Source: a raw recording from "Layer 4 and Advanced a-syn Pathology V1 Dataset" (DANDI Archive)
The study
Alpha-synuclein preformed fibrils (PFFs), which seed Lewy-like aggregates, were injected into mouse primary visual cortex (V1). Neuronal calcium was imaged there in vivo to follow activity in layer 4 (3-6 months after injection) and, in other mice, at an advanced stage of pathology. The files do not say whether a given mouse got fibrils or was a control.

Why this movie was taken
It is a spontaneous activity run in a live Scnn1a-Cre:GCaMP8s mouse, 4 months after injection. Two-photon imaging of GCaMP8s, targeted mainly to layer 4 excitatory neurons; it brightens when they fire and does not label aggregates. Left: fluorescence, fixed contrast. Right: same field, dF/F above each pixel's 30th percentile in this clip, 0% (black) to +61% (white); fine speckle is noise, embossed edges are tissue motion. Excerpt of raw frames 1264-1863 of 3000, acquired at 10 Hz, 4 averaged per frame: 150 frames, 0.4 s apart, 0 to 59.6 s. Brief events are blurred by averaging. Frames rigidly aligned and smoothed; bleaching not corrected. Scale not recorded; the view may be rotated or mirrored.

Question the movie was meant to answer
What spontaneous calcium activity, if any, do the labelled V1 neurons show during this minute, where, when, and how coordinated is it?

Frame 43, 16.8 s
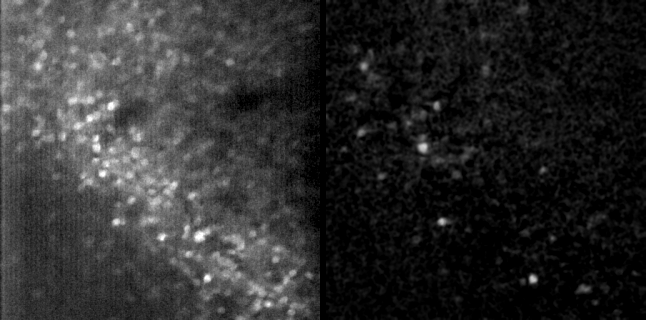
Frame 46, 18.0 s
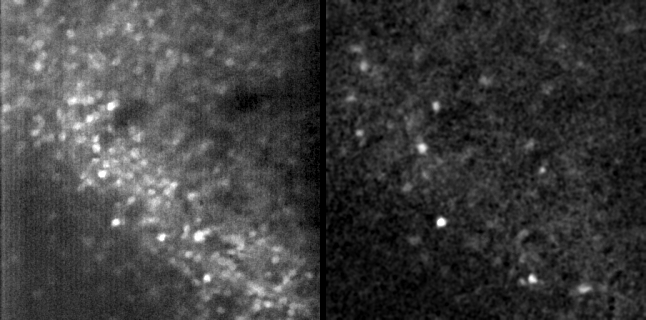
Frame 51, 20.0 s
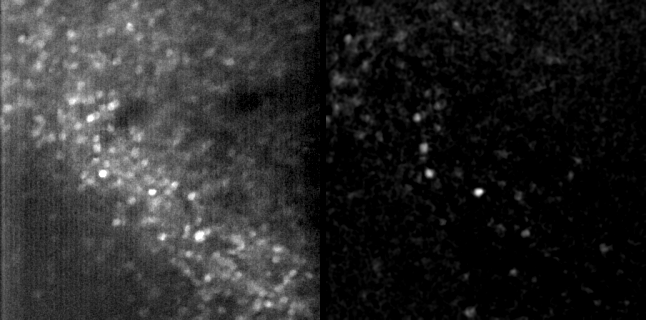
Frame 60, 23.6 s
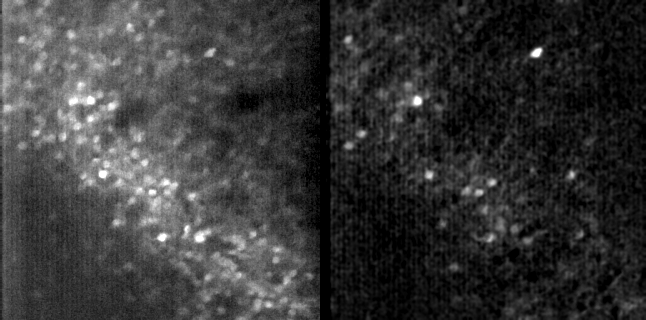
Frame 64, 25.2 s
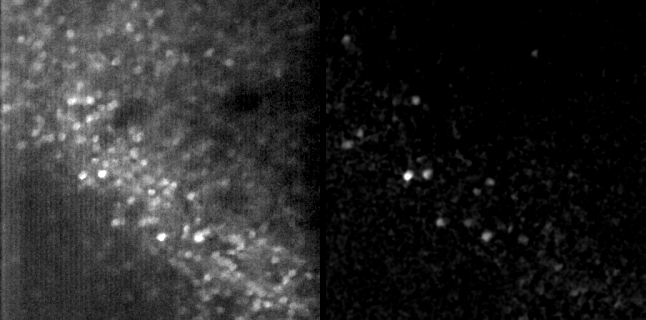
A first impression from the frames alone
The same few distant neurons are raised together in two long epochs, about 11.6-18.4 s and 30-42 s, and largely drop out between and after. Seen: one or both members of the touching pair, the small source beyond the band and the far-end neuron are all raised at 11.6, 13.6, 16.8, 18.0 and 18.4 s. They are absent or weak at 20.0-23.6 s, rejoin one at a time from about 25.6 to 30.4 s, and are raised together at 30.4, 32.0, 34.0, 36.0, 37.2, 40.8 and 42.0 s. In the deepest lull (32.0 s) they make up most of what remains. The notes followed each cell separately and stressed turnover; this adds slow, recurring co-membership across the field. Inference: a slowly recurring ensemble or shared excitability state lasting many seconds. Rival: the tissue sits at a slightly different depth in those epochs, bringing the same cells into focus. A mean correlation near zero over all pairs would not reveal one such small group.

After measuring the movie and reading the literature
Distant neurons brighten together twice, as many do
Three widely spaced cells in a mouse's visual cortex did brighten together in two long spells of roughly 7 and 12-15 seconds, but hundreds of other trios in the same minute were at least as well matched, so this looks like ordinary slow shared activity and not a special group.

First, what could not be run: recurrence of these cells outside this minute (no other movie matches the field), depth against a z-stack, and movement or gaze, which the files lack. The claim of a recurring ensemble needs the first of these, and the selection test came out against it.

The question was whether a few distant V1 neurons form a slow, recurring group. I rebuilt linear fluorescence from the left panel, removed residual shifts, subtracted local neuropil and traced each named cell.

The observation holds for three of four cells: the right member of the touching pair, the small source beyond the band, and the far-end cell. They average 22-38% up at 11.6-18.4 s and 27-39% at 30-42 s, about 0-1% in between, and 1-5% afterwards. Their slow correlations are 0.66-0.83 and positive in both parts of the clip. The left pair member keeps its own schedule, and the small source starts at 8.8 s and dips within the first epoch.

Depth was the main artefact to exclude. With active cells masked and motion regressed out, the background texture shared by the two epochs was 0.14, unremarkable against time-shifted epochs (p 0.29); a simulated 10% admixture of another plane gave 0.47. Unmasked maps were borderline, and mild blur would have escaped the test, though it changes these cells by only a few percent, downward. Staggered onsets also argue against one axial shift.

Selection decides it. Alone, the trio beats circular shifts (p about 0.001). But 1210 of 341,376 triplets in this field are at least as consistent across both parts (null median 69); with stricter detrending and shorter smoothing, 278-478 still match it while the null falls to 0-6. So chance alone is a poor account of the trio, but the trio is not distinctive.

What is seen is a population property: pair correlations persist across the clip in 5 of 5 movies from three mice (0.19-0.34), surviving detrending and removal of population events. Non-cell points reach 0.06-0.15, so some contamination may contribute. It says nothing about fibrils, because treatment is not recorded. The cause is untested; shared brain state, movement or gaze are inferences.

The record reports no such analysis and no paper was found. Recurring co-active groups in spontaneous mouse visual cortex are established in layer 2/3 (PMC8376248). This is real co-activity, over-read as a special group.

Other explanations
1. A specific, slowly recurring ensemble of these cells. For: high correlation in both parts of the clip, trio-only p about 0.001. Against: 278-1210 triplets as good, depending on the test; one of four cells does not follow; only two epochs. The needed test, recurrence in the other 2400 raw frames or another run of the same field, could not be run. About 0.08.

2. Epoch-specific depth change. For: raw difference-map correlations in quiet pixels of 0.17-0.32, against a chance 97.5% bound of 0.30, partly above it; the first quiet-pixel component correlates 0.61 with the trio, though the combined fit (R2 0.59) is inside its shift null (95% 0.63). Against: with active cells masked and lateral motion removed the shared pattern is 0.14, p 0.29; a simulated 10% admixture of another plane gave 0.47. Blur of 0.8-1.0 px gave 0.32-0.44 and changes these cells by only about -4 to -6%, but blur of 0.6 px or less (0.15-0.22) would have been missed. Onsets are staggered by seconds. A z-stack is the missing test. About 0.07.

3. Coincidence of independent slow cells. For: the looser null also yields a median of 69 such triplets. Against: the field holds many times the null number in every test, and the null falls to 0-6 in the finer ones. About 0.10.

4. Neuropil bleed, lateral motion or pair crosstalk. For: non-cell points show weak persistence. Against: sharp footprints; residual shifts of at most 0.5 px; a simulated 0.5 px shift changes the cells by about 5% at most; correlations survive a neuropil coefficient of 1.0 and regression. Negligible for the three distant sites; crosstalk within the touching pair is possible.

Processing: the traces come from the fluorescence panel, so the 30th-percentile dF/F display cannot have made the epochs. No consecutive frames are identical and about 0.1% of pixel values are saturated. Averaging 4 frames and smoothing over 3.2 s hide brief firing and inflate slow correlations, but 1.2 s smoothing keeps the result. The one-minute excerpt is why only two epochs exist.

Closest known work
Nearest opened: PMC8376248 (passages read), ensembles of co-active layer 2/3 neurons in awake mouse visual cortex during spontaneous activity, recurring within and across sessions up to 46 days and tested against shuffles. Same: co-active V1 groups in spontaneous runs. Different: layer 2/3, longer recordings, formal ensemble detection, locomotion recorded. Left as new: at most the layer 4 targeting and the many-second epochs, neither established as novel here.

PMC8643497 (passages read): after striatal alpha-synuclein fibrils, layer 2/3 of S1 shows more activity and higher pairwise correlation during whisking, with no difference when stationary; traces were smoothed and compared with circular shuffles. Different area, layer and seeding route.

PMC5766587 (abstract opening only, a check, not opened): firing fluctuations up to tens of seconds with distinct ensembles in isolated mouse somatosensory cortex.

PMC7318612 (abstract opening only, a check, not opened): z-motion artefacts in awake two-photon imaging.

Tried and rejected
- First cell list merged the touching pair into one ROI, so its trio statistic tested the left member and is discarded; redone with the members separated.
- Principal components of quiet pixels against the trio: R2 0.59, inside the shift null (median 0.42, 95% 0.63), uninformative.
- Difference-map similarity without strict masking was borderline; replaced by a masked, motion-regressed test with positive controls.
- Matching the other session of this mouse at the same age to this field failed.
- Black-border detection of applied shifts returned nothing.
- Slow trends and population events as the source of the persistence: tested and rejected in all five movies.
- Movement, pupil and gaze cannot be tested. The sixth movie (gratings) was not opened.

